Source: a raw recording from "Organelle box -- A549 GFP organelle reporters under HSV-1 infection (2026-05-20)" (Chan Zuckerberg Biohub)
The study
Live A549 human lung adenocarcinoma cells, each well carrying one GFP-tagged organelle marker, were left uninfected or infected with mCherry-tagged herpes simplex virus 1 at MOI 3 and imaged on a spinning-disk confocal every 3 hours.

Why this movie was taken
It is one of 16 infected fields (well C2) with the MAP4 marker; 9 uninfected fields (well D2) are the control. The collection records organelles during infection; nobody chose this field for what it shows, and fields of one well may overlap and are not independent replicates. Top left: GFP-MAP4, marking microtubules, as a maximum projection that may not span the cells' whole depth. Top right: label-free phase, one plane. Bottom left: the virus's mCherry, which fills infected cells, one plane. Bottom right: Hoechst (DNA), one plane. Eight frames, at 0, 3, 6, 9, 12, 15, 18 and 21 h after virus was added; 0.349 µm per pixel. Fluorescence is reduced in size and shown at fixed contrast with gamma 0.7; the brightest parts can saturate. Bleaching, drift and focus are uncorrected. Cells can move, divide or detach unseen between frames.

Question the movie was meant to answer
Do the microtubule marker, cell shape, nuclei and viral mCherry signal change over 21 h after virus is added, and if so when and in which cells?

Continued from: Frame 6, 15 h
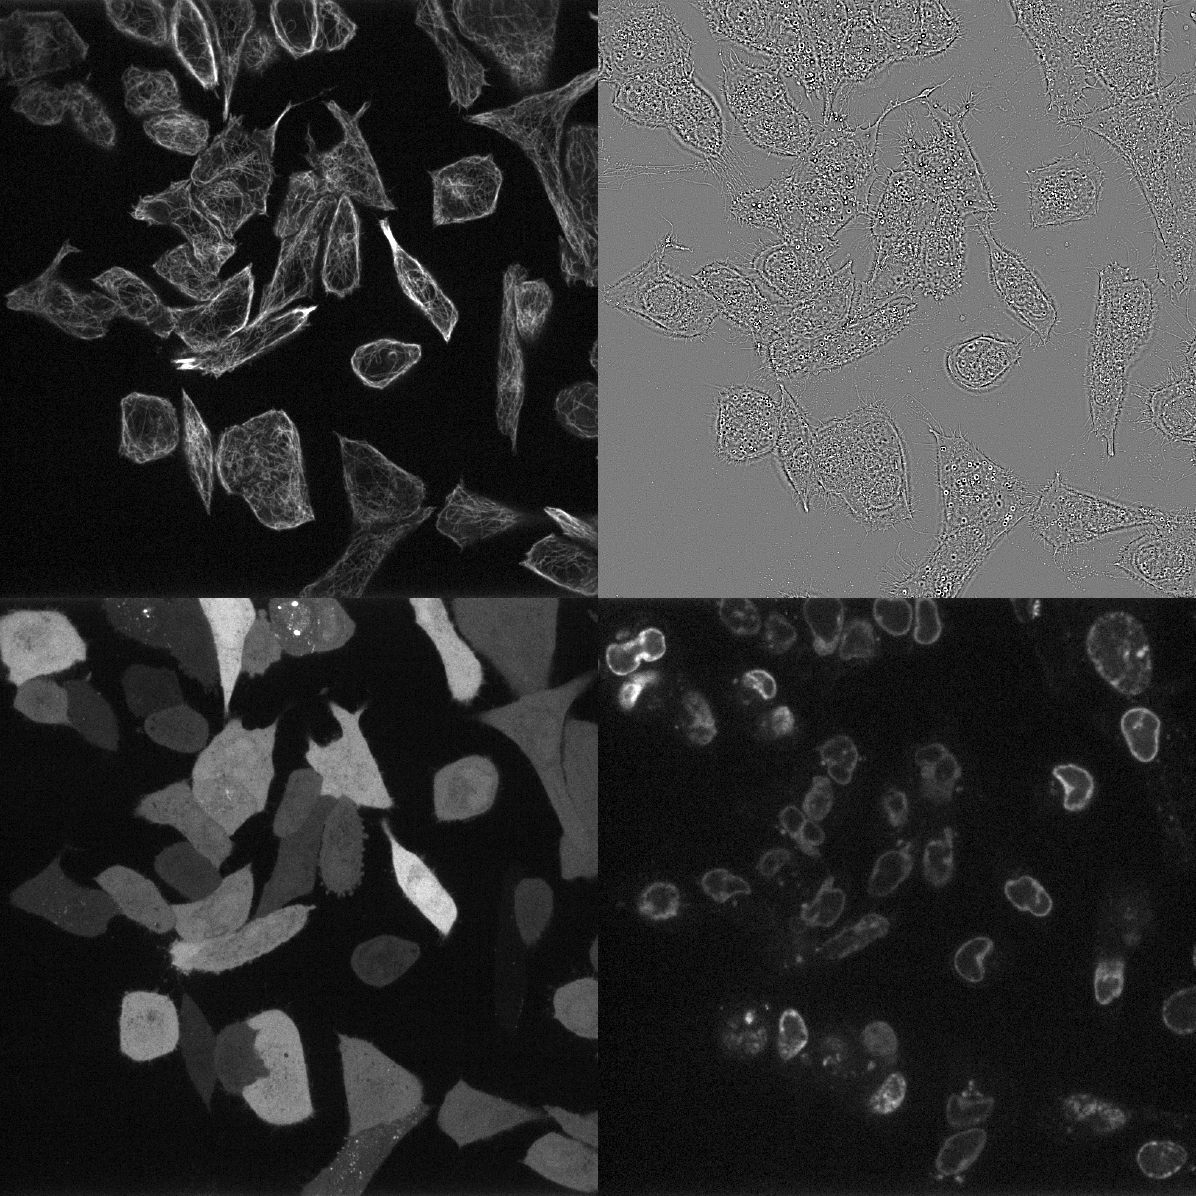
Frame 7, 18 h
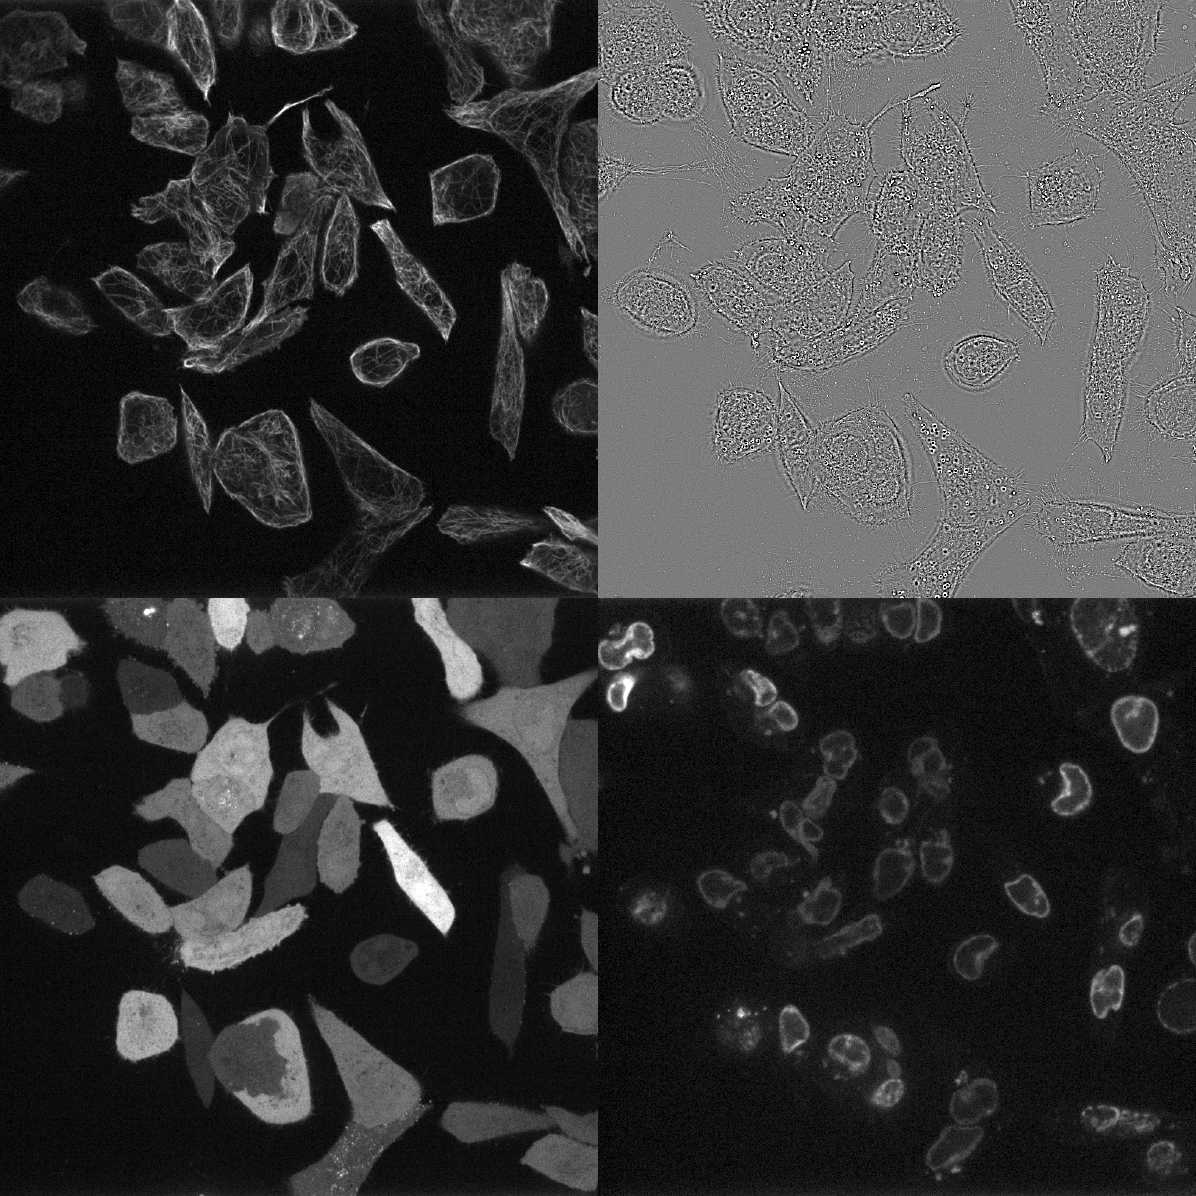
Microtubules are now being lost in individual cells. In the small cell tucked below the angular one, the crisp MAP4 filaments seen at 15 h have given way to an almost even haze, and the elongated cell on the island's lower edge is losing filaments from one half. Haze filling the cell suggests marker released from disassembled polymer; neighbours keep sharp filaments in the same image, so bleaching or focus alone is unlikely. In Vero cells the viral protein ICP0 can dismantle microtubules (PMC2882321), but it is not labelled here. Filaments still cross the brightest reporter cell, the spindle, though its intense marginal bundles have faded and its upper tip has drawn in.

Infected cells also remain mechanically active. The weakly positive partner of the bright lower cell has spread beneath or over it, from about 340 to 540 µm², and their ragged mCherry border stays sharp, so the cells have not mixed cytoplasm by fusing. A nucleus within the darker area has become a crisp ring, probably because spreading brought it into the Hoechst plane.

Elsewhere, the far-left cell has rounded into an oval with no real gain in mCherry, whereas the late tall cell and its partner have brightened. A positive process has re-entered at the left edge; if it belongs to the cell that left, that cell retracted rather than detached. Rimmed nuclei persist.

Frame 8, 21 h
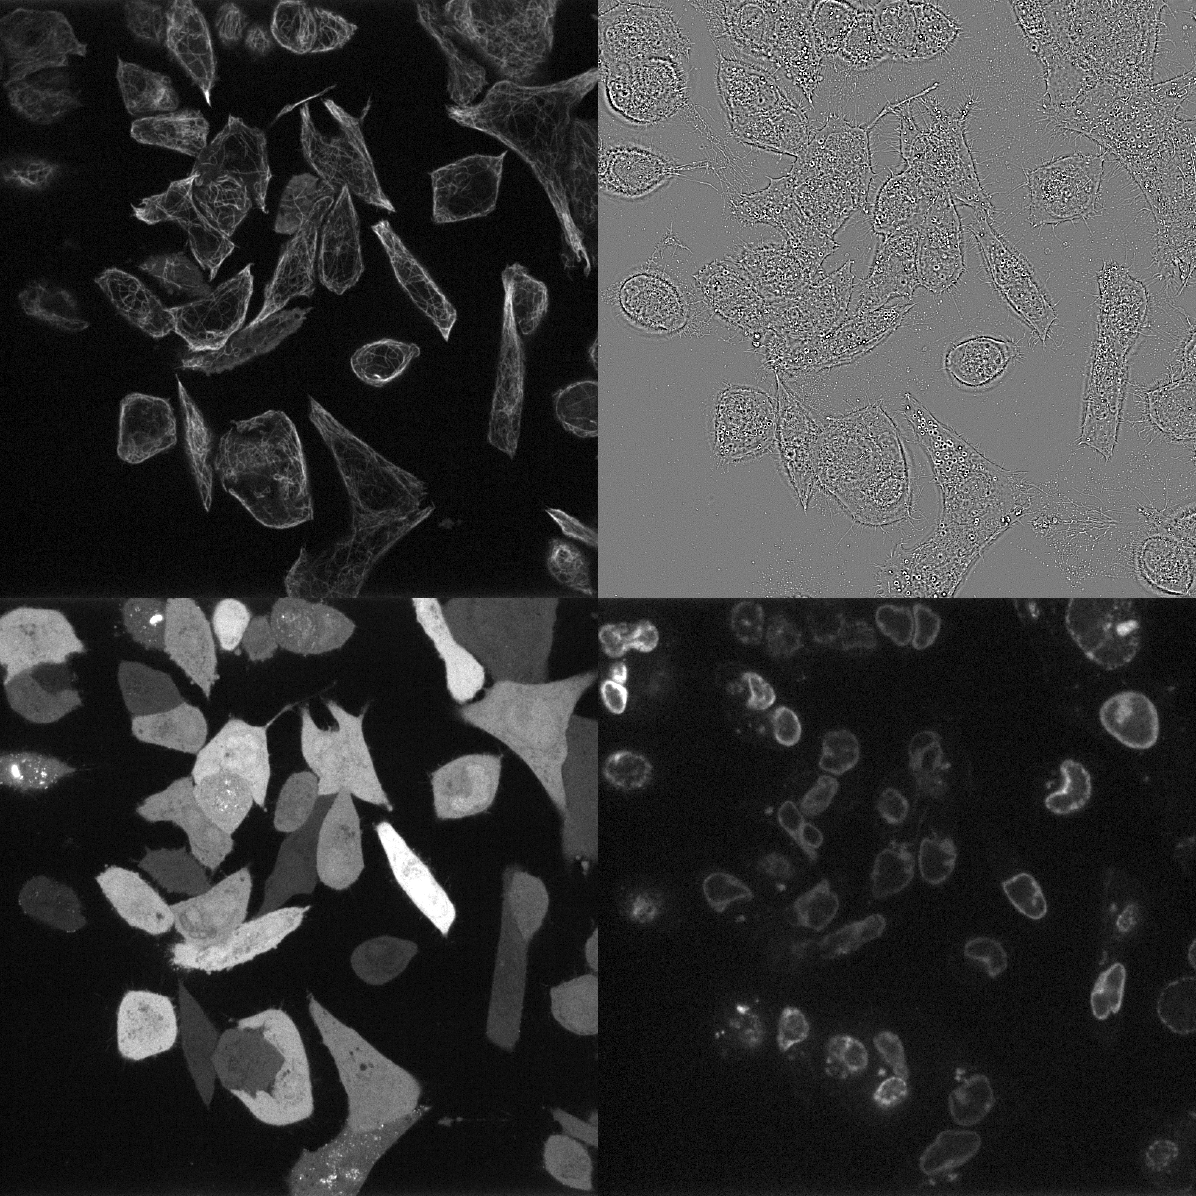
By 21 h most infected cells remain attached and still have polymerised microtubules, while viral expression continues to build: mCherry has risen in the square lower-left cell, the elongated cell on the island's lower edge and the late tall cell. Filament loss has advanced in a few cells. The lower-edge cell's filaments have largely dissolved into an even MAP4 haze, a cell left of centre is going the same way, and the small cell below the angular one remains hazy. Neighbours keep crisp filaments in the same image, so depolymerisation is more likely than bleaching or defocus.

Adhesion is failing locally. A moderately positive cell near the lower right has vanished with its nucleus, leaving residue and retraction fibres; it detached or withdrew past the edge. The punctate left-edge cell is back as a compact body with a tail, so its absence was probably retraction. Below the island, the weaker partner has drawn back from about 540 to 460 µm², so part of its spreading was temporary.

The small square cell's nucleus still curves around a pocket poorer in mCherry than the nucleus, probably crowded membranes or a viral assembly region; no marker tests this. Reporter level still does not predict microtubule state: the hazy cells range from modest to strong mCherry, whereas the brightest cell, the spindle, keeps its filaments.

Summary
A549 cells use microtubules for shape and transport; HSV-1 exploits those tracks, then replicates in the nucleus. At 0 h the cells were spread, with filamentous GFP-MAP4, textured nuclei and no mCherry. By 3 h many had retracted, and by 6 h the island had broken into compact cells tethered by retraction fibres, while only a few expressed detectable mCherry. Expression spread through most of the island by 9–12 h and reached late cells by 15 h, probably reflecting differences in viral dose or speed of expression, or secondary spread. Over the same period, the radial microtubule foci seen at 3 h gave way to meshes and marginal bundles, and Hoechst-bright nuclear rims became common, consistent with chromatin displacement by viral replication. From 12 to 21 h, mCherry kept accumulating, while some cells shortened, re-spread or overlapped neighbours. Most stayed attached and kept polymerised microtubules at 21 h. From 18 h, however, MAP4 filaments in a few cells dissolved into an even haze, and one lower-right cell detached or withdrew by 21 h.

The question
Yes, all four features change. Shape changes first, by 3 h and strongly by 6 h, in cells with and without detectable mCherry. The reporter appears at 6 h in a few cells, is widespread by 9–12 h and reaches late cells by 15 h. Microtubule rearrangement is evident by 6 h and marginal rings by 9–12 h; outright filament loss starts at 18 h and affects only a few cells. Rimmed nuclei are suggestive at 6 h and common by 12 h, reaching about half to 70% of measurable nuclei. Reporter level did not predict shape or microtubule pattern. In two uninfected fields the cells stayed spread, went on dividing and closed their gaps; mCherry stayed at background and at most 5% of nuclei were rimmed. A second infected field broke up and turned on mCherry on much the same schedule, with rims in fewer nuclei. This ties the changes to the inoculated well, but with one well per condition, not to a particular viral step. Control MAP4 is out of focus at 0–3 h in at least one field, and three-hour gaps, bleaching and single-plane Hoechst limit timing and intensity comparisons.

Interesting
Retraction preceded detectable mCherry, and the small square cell fully re-spread by 12 h. The uninfected cells did not retract, so entry or early viral genes could trigger contractility, though something else in the inoculum could. The order is clear, the cause uncertain. Compare UV-inactivated virus, virus-free inoculum and Rho-kinase inhibition.

The former teardrop cell had a marginal microtubule ring and a rimmed, indented nucleus while its mCherry stayed low, and late filament loss struck cells of modest and strong mCherry while the brightest cell kept its filaments. Reporter output may therefore be a poor measure of viral stage, perhaps because protein synthesis or viral genome number differs. ICP0, which can dismantle microtubules in Vero cells (PMC2882321), is a candidate for the loss. The mismatch is clear in these cells, but its generality is unknown. Stain ICP0, ICP4, ICP8 and a late protein, with centrosome and tubulin markers, in tracked cells.

A weak-mCherry cell came to lie within the outline of its bright neighbour from 15 to 21 h, with a sharp border between them. This argues against cytoplasmic fusion and suggests overlap, or less likely engulfment; I am confident only of the separate contents. Membrane labels and frequent z-stacks would distinguish these.

